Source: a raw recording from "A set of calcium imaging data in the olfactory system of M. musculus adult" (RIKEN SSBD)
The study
The authors use in vivo two-photon GCaMP imaging at several stages of the mouse olfactory system, comparing activity during nasal airflow (natural breathing, artificial sniffing or continuous flow) and during odors at several dilutions.

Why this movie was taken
It is one trial of a concentration series that also includes octylamine and blank trials. It shows the olfactory bulb of a living, tracheotomized mouse with GCaMP3 in mitral/tufted cells (probably dendrites in glomeruli, inferred). The odor, 'Pna' (probably phenethylamine) at 1:2700, is read from the file label. Artificial sniffing runs at one cycle per 0.6 s (inferred). Stimulus times are not recorded; onset at about 55 s is inferred from other sampled trials in the series. Both panels show the same 509 x 24 µm strip. Top: fluorescence (gray). Bottom: dF/F against the mean of 48-53 s: black no change, red +30%, yellow +80%, white +150% or more, blue -25%, cyan -50%. There are 207 frames, 0.106 s apart, each the mean of 3 scans, covering 48.0-69.8 s of a 73 s recording. The dF/F is blurred by 4 µm; motion, bleaching and detector offset are not corrected.

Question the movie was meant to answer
Does fluorescence in this strip change around the inferred odor time or with the sniff cycle at this dilution, and if so where, in which direction and for how long?

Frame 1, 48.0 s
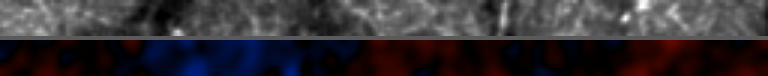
Mitral and tufted cells, the output neurons of the olfactory bulb, are being filmed at rest, before the inferred odor time. Each normally sends an apical dendrite into one glomerulus, where axons of olfactory sensory neurons sharing one receptor type release glutamate onto it. The resulting depolarization admits calcium, which GCaMP3 reports as brighter fluorescence, while periglomerular and granule cells restrain the output by inhibition. Airflow alone can drive this circuit, because many sensory neurons also respond to mechanical stimulation, so artificial sniffing may pace the dendrites even without odor. The trial asks whether a dilute amine, probably phenethylamine, adds to, suppresses or leaves unchanged that ongoing activity.

The strip crosses patches of fine, tangled processes, probably glomerular dendritic tufts, separated by darker gaps that may be vessels or glomerular borders. Calcium is near baseline but uneven: one broad territory left of center sits modestly below its own 48-53 s mean, while the tissue to its right and near the far right end is slightly above. This grouping suggests that neighboring glomeruli fluctuate separately, perhaps at different sniff phases, although slight tissue motion could contribute. One frame cannot reveal a rhythm, and none of this can yet be attributed to odor.

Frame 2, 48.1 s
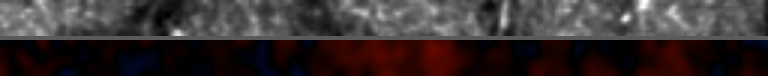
The resting dendrites are still fluctuating before the inferred odor time. Within about 0.1 s, the broad territory that was below its mean returns nearly to baseline, leaving only faint negative patches, while the neighboring tufts between it and the next dark gap rise further, still by well under 30%. The tissue beyond that gap changes less.

A small depolarization shared by dendrites of one or more glomeruli could do this: sensory axons driven by airflow would release glutamate, calcium would enter the tufts, and GCaMP3 can begin to brighten within roughly this time. The spread across whole patches argues against independent pixel noise. Yet neighboring areas shift upward together and the fine texture alters slightly, so tissue moving through the focal plane with the airflow or pulse remains possible. The low territory was therefore a passing state, not evidence of sustained inhibition. Only recurrence every 0.6 s would tie the change to sniffing.

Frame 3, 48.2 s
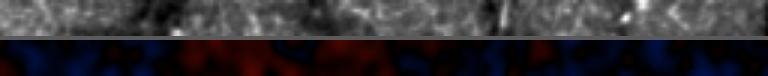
The dendrites of the middle tuft do not hold their rise: within about 0.1 s their average falls from some 7% above the mean to about 1%, and tissue farther right dips slightly below. Meanwhile the left territory, low at 48.0 s and near baseline at 48.1 s, becomes the raised one, about 4% above its mean, so the two territories are out of step rather than moving together.

A small calcium swing could reverse this quickly. GCaMP3 signals in beating heart cells fall in about 0.2 s (PMC4630588), and a shallow, ongoing modulation need not clear completely between peaks. Glutamate arriving at the left glomerulus slightly later than at the middle one would give this hand-over. The tissue moves by less than 0.2 µm within the image plane, too little to shift whole territories, although a small change of depth cannot be excluded. The swing is only a few percent and less than half an inferred sniff has passed, so neither sniff-locking nor inhibition is shown yet.

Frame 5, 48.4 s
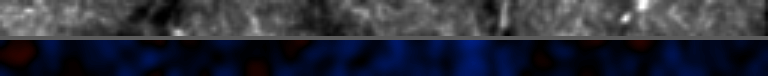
The dendrites are still unstimulated, and most of the strip now sits slightly below its own mean, by about 5% or less on average in each territory. The decline is staggered: tissue right of the middle dark gap dips first, while the left territory keeps its faint elevation about 0.1 s longer before losing it. By then the far right end is already returning toward baseline, and the middle tuft is at its lowest, especially beside the dark gap bordering the bright upright process.

A lull in airflow-driven glutamate release between artificial sniffs could lower calcium in several glomeruli at slightly different times, and the order of the fall matches the order of the preceding rise. The tissue barely shifts within the image plane, so sideways displacement is a weak explanation, though movement in depth is not measured. Granule or periglomerular inhibition cannot be inferred from so shallow a change. With less than one 0.6 s cycle filmed, sniff-locking is still untested, and this dip widens the known range of resting fluctuation.

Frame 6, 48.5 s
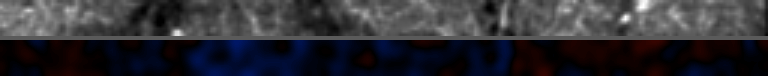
The mitral and tufted dendrites remain at rest, but the strip is no longer low throughout. Tissue beyond the bright upright process moves from just below its mean to slightly above it, the middle tuft climbs back from about 5% below to nearly its mean within about 0.1 s, and the left-of-center territory stays low and becomes the clearest negative patch.

That territory was also low at 48.0 s, with tissue farther right raised, so a similar arrangement is returning after about 0.5 s, near the inferred 0.6 s sniff cycle. The middle tuft is again moving up while the left territory is down. Airflow-driven glutamate release reaching glomeruli at different phases could produce this. The match is not yet complete, since the middle tuft has only reached its mean, and a single return could be chance. In a tracheotomized mouse, pulse or tracheal breathing could move tissue independently of nasal airflow, but the dendrites have shifted very little within the image plane. Further cycles are needed to establish a rhythm.

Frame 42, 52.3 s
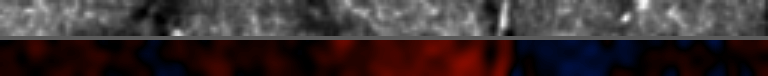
The mitral and tufted dendrites are still at rest before the inferred odor time, and they are paced by the artificial sniff. The middle tuft has crested about every 0.6 s since 48.5 s, near 48.7, 49.3, 49.9, 50.4, 51.1, 51.7 and 52.2 s. In the latest cycle it climbs from about 6% below its mean to about 10% above in some 0.2 s, with spots near 16%, the largest rise so far. The bright upright process rises with it and probably belongs to the same glomerulus, while the tissue beyond is slightly low. That farther tissue had its own larger swings, to about 10% above its mean, between 49.8 and 51.1 s.

The left territory follows the same rhythm about 0.17 s late, so it sinks as the middle tuft climbs and peaks just after it. This steady lag supports airflow-driven glutamate release reaching glomeruli at different phases, which simple sideways motion of a few tenths of a micrometer at most cannot explain. The cause of the delay, sensory timing or local inhibition, is not visible. An odor response must exceed this resting swing.

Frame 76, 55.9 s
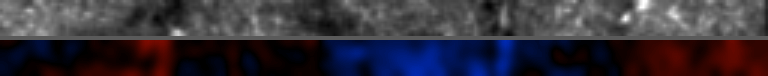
The mitral and tufted dendrites of the middle tuft have moved from their sniff-paced swing into a sustained low state at the inferred odor onset. After one more crest at 54.7 s, about 11% above rest, the tuft falls below its mean by 55.0 s and reaches about 15% below at 55.6 s, with spots near 19% below. It then recovers only to about 10% below instead of cresting. The upright process dims with it, as expected if it belongs to that glomerulus, while the tissue beyond dips by only about 5%.

As this tuft falls, other dendrites gain calcium. The tissue around the left dark gap brightens from 55.2 s, and the far right territory turns from about 8% below rest at 55.5 s to 8% above at 55.8-55.9 s.

Reduced glutamate release or local inhibition could lower the middle tuft. However, in a blank trial of this series the same tuft also drops near 55 s, by about 9%, so a change in airflow or a valve probably causes much of the fall. The blank shows no rise around the left gap, so that rise is probably odor-linked.

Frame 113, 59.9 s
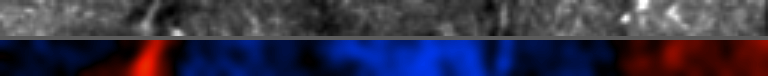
The odor period now shows excitation and suppression side by side. The far right dendrites have stayed above rest since about 56.2 s, averaging some 12% above, with sniff-paced crests reaching about 20% on top. Their calcium never returns fully to baseline between sniffs, so airflow carrying the amine is probably keeping their sensory axons releasing glutamate. A branched process there brightens with its territory, as a filling dendrite would. In the blank trial this territory returns to rest, so the sustained part is probably odor-driven.

The middle tuft remains about 13-17% below rest, with spots near 22%, and its sniff swing is flattened to under half its resting size. The same tuft in the blank keeps about two thirds of its swing and a shallower deficit, so the odor probably deepens a drop that airflow or valve switching starts. The left-of-center territory and the tissue beyond the upright process are also mildly low.

In the left dark gap a slanted process, faint but already present at rest, brightens steadily from 58.6 s to about 20% above. It brightens at this stage in the other odor trials examined and not in the blank, and the dendrites around it keep their positions. A slow calcium rise in one neurite therefore explains it better than focal drift.

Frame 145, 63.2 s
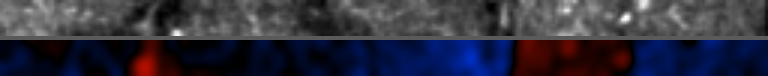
The response pattern switches over in this interval. The far right dendrites, above rest throughout the odor period, give one last and largest burst, about 33% above rest at 61.1 s, then fall to baseline by 62.2 s and now swing between about 8% below and baseline. The burst is strong enough to suggest a final surge of sensory input as delivery changed, but the stimulus end is not recorded.

The middle tuft is released from 61.7 s: it recovers from about 16% below rest, swings back down, and reaches about 2% below at 63.0 s before sinking again, so its sniff-paced swing is returning on a lowered level. Bleaching cannot reverse like this. In the blank trial the tuft also rises at 61.4 s, so the end of an airflow or valve change probably contributes.

Beyond the upright process, the territory jumps from about 3% below rest to about 12% above between 61.5 and 62.0 s and stays raised, cresting again at 63.0 s. Rebound from inhibition, or sensory input that was masked until the odor thinned, could do this. The left-of-center dendrites still crest slightly after the others, which keeps the separate sniff phases. The process in the left gap peaks near 61 s, fades by 62 s and brightens again around 63 s.

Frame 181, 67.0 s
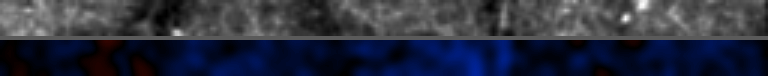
The mitral and tufted dendrites are back to swinging with the sniff, although not all at their former level. The middle tuft again moves through most of its resting range each cycle, but around a mean some 5% below rest: it rises to about 3% above at 66.6 s, then falls some 10% below at 66.9 s. The far right dendrites, excited until about 62 s, now stay about 3-11% below rest for the whole cycle, as after adaptation or lingering inhibition; bleaching may add a little.

Beyond the upright process, the neighboring territory has held its elevation, with crests of about 10% as late as 66.1 s, and loses it between 66.6 and 66.9 s. This delayed excitation therefore lasts about 5 s and outlives the middle tuft's release. Slow clearance of odor or fading rebound could time it.

The left-of-center dendrites crest at 66.8 s, about 0.15 s after the middle tuft, the same order as at rest. The stimulus has changed the levels of several territories without erasing their relative sniff timing. The process in the left gap has returned nearly to its resting brightness by 64 s, as a calcium signal ending after the odor would.

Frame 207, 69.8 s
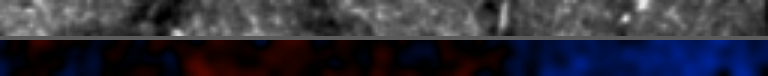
The mitral and tufted dendrites end the movie in a staggered, sniff-paced swing, about 15 s after the inferred odor onset. The middle tuft starts this cycle about 8% below rest, climbs to about 5% above at 69.6-69.7 s and then sinks toward baseline. The left-of-center dendrites rise only at 69.8 s. Tissue beyond the upright process nears its mean at 69.6 s, then falls about 6% below it, and the far right end falls about 10% below.

The same order appeared 3.0 s earlier, five inferred sniffs back, and the lag of the left-of-center dendrites matches the one before the odor. That supports airflow-driven glutamate release reaching glomeruli at different phases. Because this territory lies between two that crest before it, a wave of tissue motion is unlikely, and in-plane movement stays at 0.3 µm or less.

The middle tuft's deficit has largely gone. Its swing has regained almost its full size, around a mean about 4% below rest. The blank trial ends at a similar level, so that remainder is probably bleaching or slow drift rather than lasting suppression. Excitation has also ended in every territory that showed it.

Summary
Mitral and tufted cells receive glutamate from sensory axons in glomeruli. Airflow can drive those axons without odor, and local inhibitory cells limit the resulting dendritic calcium, which GCaMP3 reports. From 48 to 55 s the territories swing with a clear 0.60 s period, by about ±5-10% on average. The left-of-center territory lags the middle tuft by about 0.17 s, here and in the blank and other odor trials examined, so glomeruli keep their own sniff phases.

Around 55 s the strip splits. The middle tuft falls and stays about 10-17% below rest until 61.7 s, with its sniff swing cut to under half. The far right territory rises from 55.7 s, stays about 12% above rest with sniff-paced crests near 20%, bursts to about 33% at 61.1 s and ends by 62.2 s. A neurite in the left dark gap brightens slowly, peaking near 61 s. The territory beyond the upright process is slightly low until 61.6 s, then raised until about 66.7 s. Resting order then returns. The stated changes include detector offset, so real changes are probably larger.

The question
Yes, fluorescence changes both with the sniff and around the odor time, in opposite directions in different places. Sustained excitation lies at the far right (55.7-62.2 s) and in the left gap (55.2-64 s), suppression in the middle tuft (55.0-61.7 s), and delayed excitation beyond the upright process (61.6-66.7 s).

The one blank trial examined helps assign cause. It lacks the left-gap rise and most of the far right rise, so these are probably odor-driven. It shows the middle tuft falling about 9%, from 55.1 to 61.4 s, against about 13% here. Much of that suppression probably comes from an airflow or valve change, or from trace odor in the blank line, and the odor deepens it. In-plane movement never exceeds about 0.3 µm and fine structures keep their places, so sideways motion and large focal drift are unlikely; small depth changes are unmeasured.

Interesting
1. Odor flattens the middle tuft's sniff rhythm more than the blank does. The swing keeps about two thirds of its size in the blank, about 37% here and about 10% at the stronger 1:300 dilution of the same odor. Reduced airflow-driven release may be the cause: in other work, suppressed calcium in these cells nearly always came with suppressed glutamate input (PMC8059884). An indicator near its floor could also flatten the swing. I am fairly sure of the loss, unsure of its cause. Imaging glutamate on these dendrites with repeated blanks would test it.

2. The territory beyond the upright process is excited late. It rises at 61.6 s here, but already at 58.9 s at 1:300, and early in the blank, at 55.6 s. An off-response, as juxtaglomerular neurons can show (PMC3578271), does not fit 1:300, where the rise comes before the middle tuft is released. Release from inhibition, or slow odor build-up, remains possible. Confidence is moderate for the timing and low for the mechanism. Varying odor duration would separate these.

3. The far right burst at 61.1 s comes about 0.7 s before the middle tuft recovers. A similar late burst appears in the three other odor trials examined and not in the blank, so it may be a last pulse of odor as delivery switches. Confidence is moderate. Recording valve state and odor concentration at the nose would test it.

